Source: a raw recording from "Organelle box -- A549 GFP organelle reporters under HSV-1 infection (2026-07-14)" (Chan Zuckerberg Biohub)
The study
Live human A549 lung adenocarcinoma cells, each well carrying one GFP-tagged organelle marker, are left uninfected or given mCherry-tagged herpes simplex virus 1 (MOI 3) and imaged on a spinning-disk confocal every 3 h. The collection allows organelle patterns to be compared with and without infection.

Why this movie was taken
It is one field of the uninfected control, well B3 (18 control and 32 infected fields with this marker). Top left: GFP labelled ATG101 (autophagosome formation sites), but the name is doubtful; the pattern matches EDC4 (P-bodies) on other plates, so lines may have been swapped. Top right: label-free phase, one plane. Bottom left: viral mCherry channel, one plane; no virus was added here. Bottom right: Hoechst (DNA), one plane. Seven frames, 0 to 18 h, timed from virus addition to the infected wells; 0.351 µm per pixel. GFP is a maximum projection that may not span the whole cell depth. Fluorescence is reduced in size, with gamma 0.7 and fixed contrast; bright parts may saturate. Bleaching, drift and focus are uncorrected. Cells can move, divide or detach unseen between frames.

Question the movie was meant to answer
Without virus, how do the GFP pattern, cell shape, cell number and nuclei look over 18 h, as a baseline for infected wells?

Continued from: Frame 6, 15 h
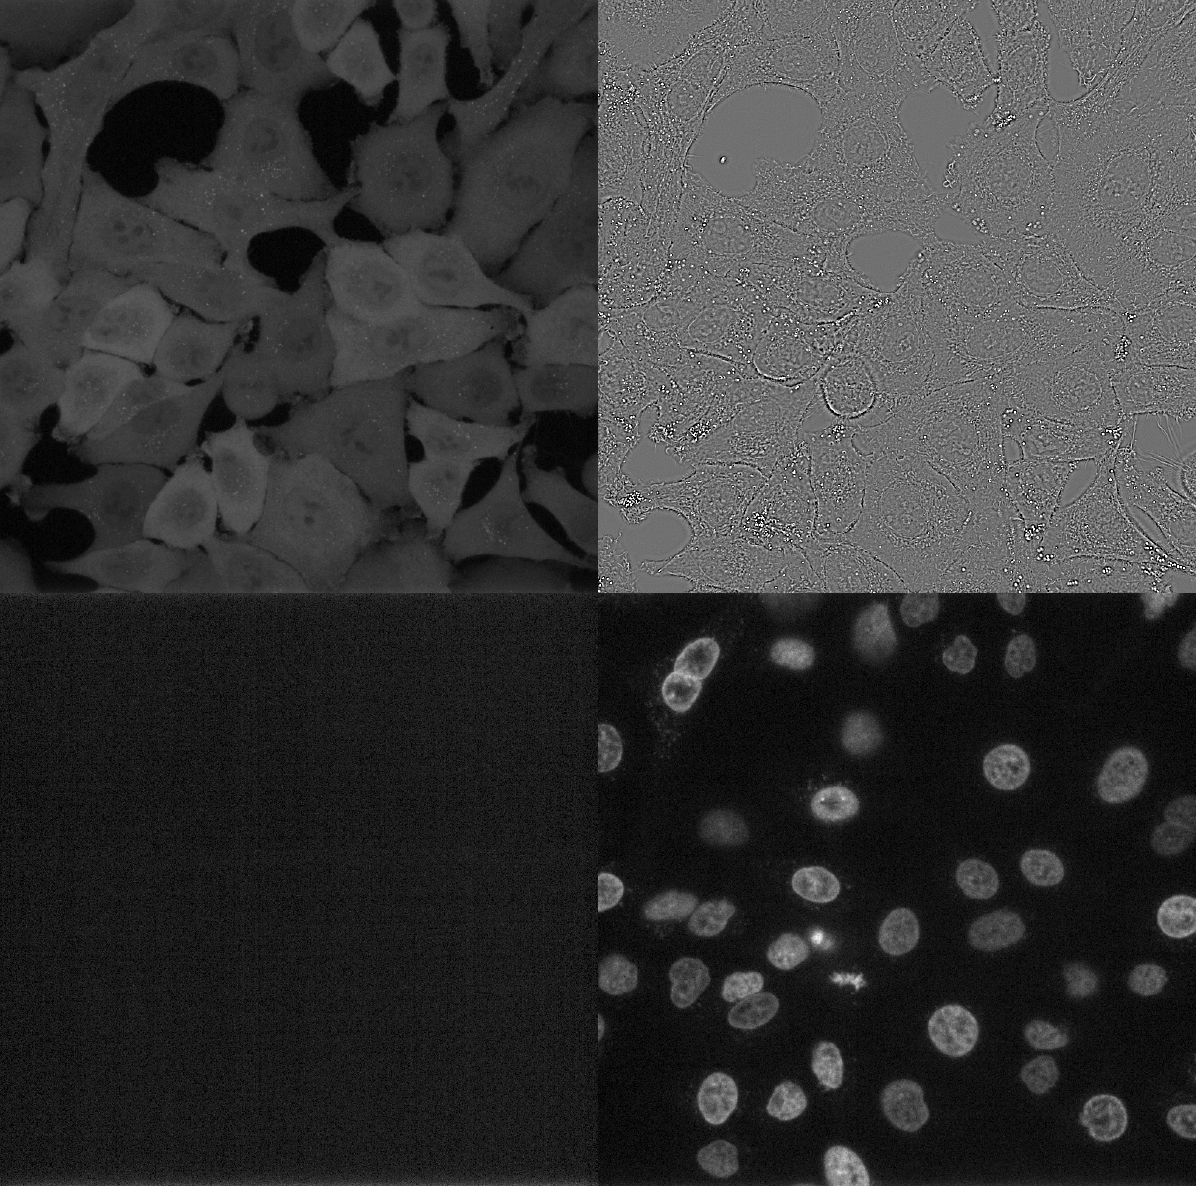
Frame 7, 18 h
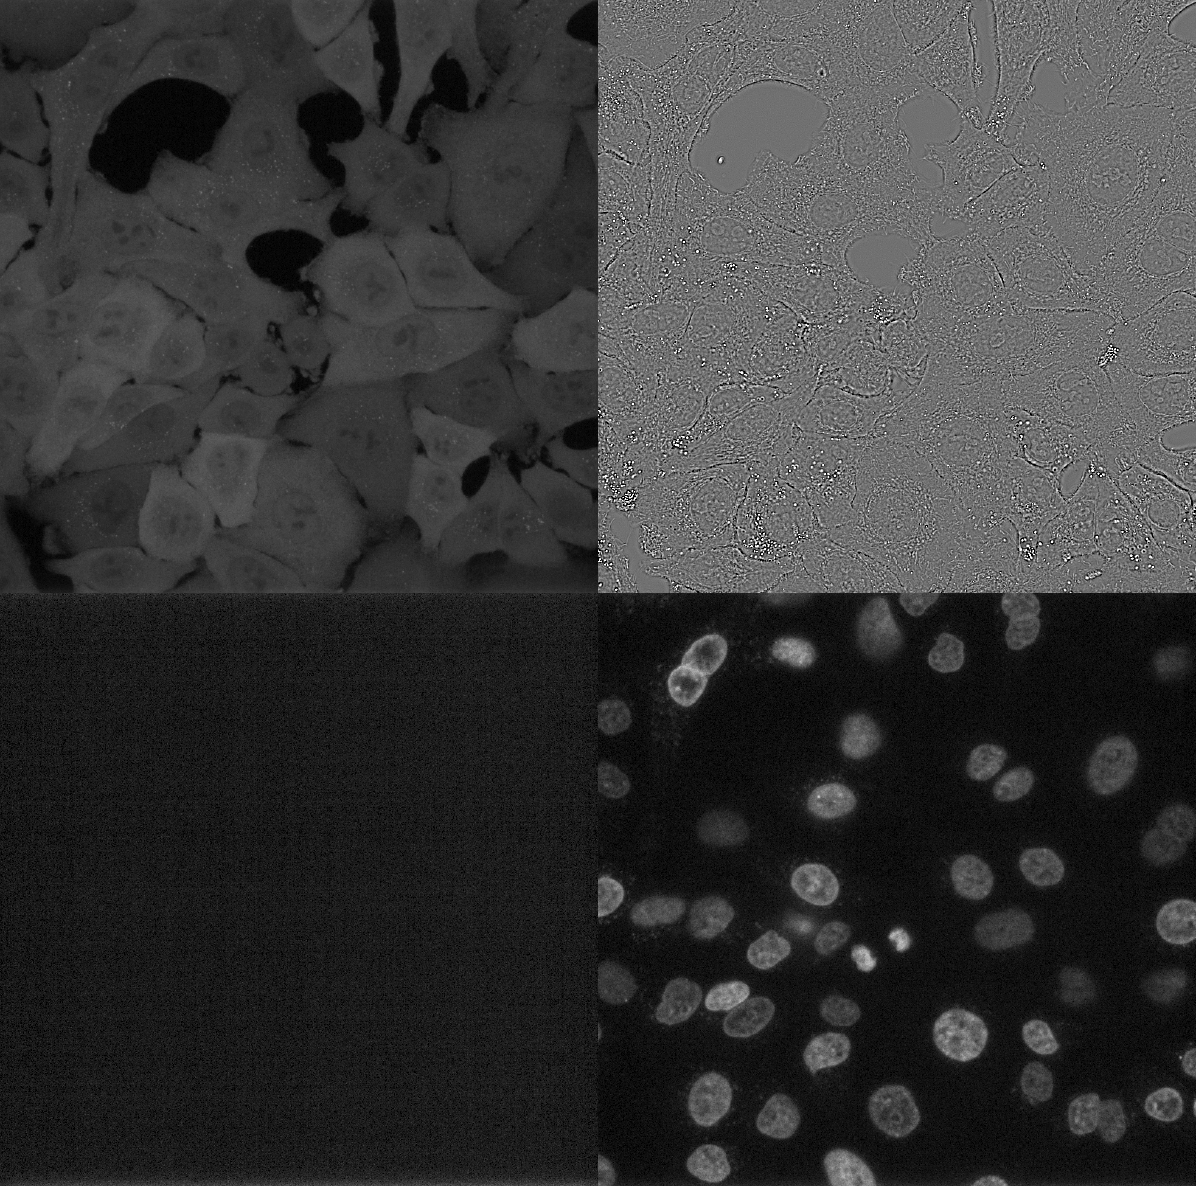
The uninfected layer keeps dividing, so the burst at 15 h has continued. The cell in metaphase then has probably produced the two small interphase nuclei now on either side of the old plate, along its expected spindle axis. Its neighbour, in interphase at 15 h, has since entered mitosis and now holds two separated, still condensed chromosome masses in small paired bodies, consistent with late anaphase or telophase. The large round nucleus in the upper right has become two smaller ones in flattened daughters. At the left edge, one large flat cell has become two, each with a small nucleus and a fresh border between them. Two touching nuclei replace one in a lower-right cell, from division or failed cytokinesis. The right-edge rounded cell has respread, which fits mitotic exit, but only one partly visible nucleus lies there, so division is not confirmed.

Daughters and crawling neighbours close several gaps, leaving about a tenth of the field bare, though the largest gap persists. Puncta remain sparse and faint, without an abrupt change. The early touching nuclei keep bright rims and dim centres, so focus alone may not explain them. With no viral signal, such rims, mitotic rounding and occasional death belong in the baseline.

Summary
Uninfected A549 cells crawl, spread and divide, turning a gapped layer into a nearly continuous one: bare area falls from almost half the field to about a tenth in 18 h. Their GFP-tagged protein is mostly diffuse with scattered puncta, which could be autophagosome initiation sites or P-bodies. At 0 h one pair is finishing mitosis. At 3 h two mothers hold metaphase plates in retracted bodies that keep thin fibres attached, and by 6 h four daughters are flat again. A quiet interval of growth and crawling follows at 9 h. Division resumes by 12 h, six mothers probably divide by 15 h, and further divisions follow by 18 h, when one cell is in late anaphase or telophase. Daughters respread into gaps, which probably accounts for much of the closure along with crawling neighbours. Puncta per cell area halve between 0 and 3 h, thin further to 9 h, rebound at 12 h and are sparsest at 15 to 18 h. The diffuse pool dips at 3 h, then mostly recovers. A compact DNA body at 0 h suggests little death; a blur or lobed body stays near its position later, so it may be one remnant.

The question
The movie answers this partly. Shape and division are clear: mitosis brings brief rounding, then respreading, and the layer fills in. Nuclei rise from about 40 to just over 50, though cells crossing the edge make that net figure approximate. Most nuclei stay smooth and textured, but a few show bright rims and dim centres without virus from 0 h on. The viral channel stays dark throughout. The GFP baseline is weaker. Puncta fade unevenly, but bleaching, focus and denser packing cannot be separated, and the tag is uncertain. The 12 h rebound coincides with blurred nuclei, which points to focus. Three other control fields and one infected field lose a similar share of puncta by 3 h, before that infected field shows viral signal, so an early drop in infected wells need not be viral.

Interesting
First, the tagged protein seems to enter nuclei but avoid nucleoli, which appear as dark patches inside some nuclei from 0 h and many later. ATG101 is small enough that its fusion might pass nuclear pores; EDC4 is large. This hints at ATG101 but could be free tag, background fluorescence or cytoplasm above and below the nucleus in the projection. One metaphase cell at 3 h also keeps bright puncta, although P-bodies mostly disperse in mitosis in other lines (PMC3534667). Confidence is low; sequencing the tagged locus, a western blot and DCP1A or ULK1-complex co-staining would test it.

Second, sisters share GFP brightness: the bright cell at 9 h gives two bright daughters, still bright at 15 h. Expression may be inherited over a division, although compact, thick cells also look brighter. Confidence is moderate; z-stacks and lineage tracking against a volume marker would separate these.

Third, the touching nuclei stay paired from 0 to 18 h with persistent rims and Hoechst specks, while nearby cells divide and their own cell's puncta dwindle. They may belong to a binucleate, arrested cell. Confidence is low to moderate; membrane, lamin, mitochondrial DNA and lysosome staining, EdU labelling and a mycoplasma test would help.

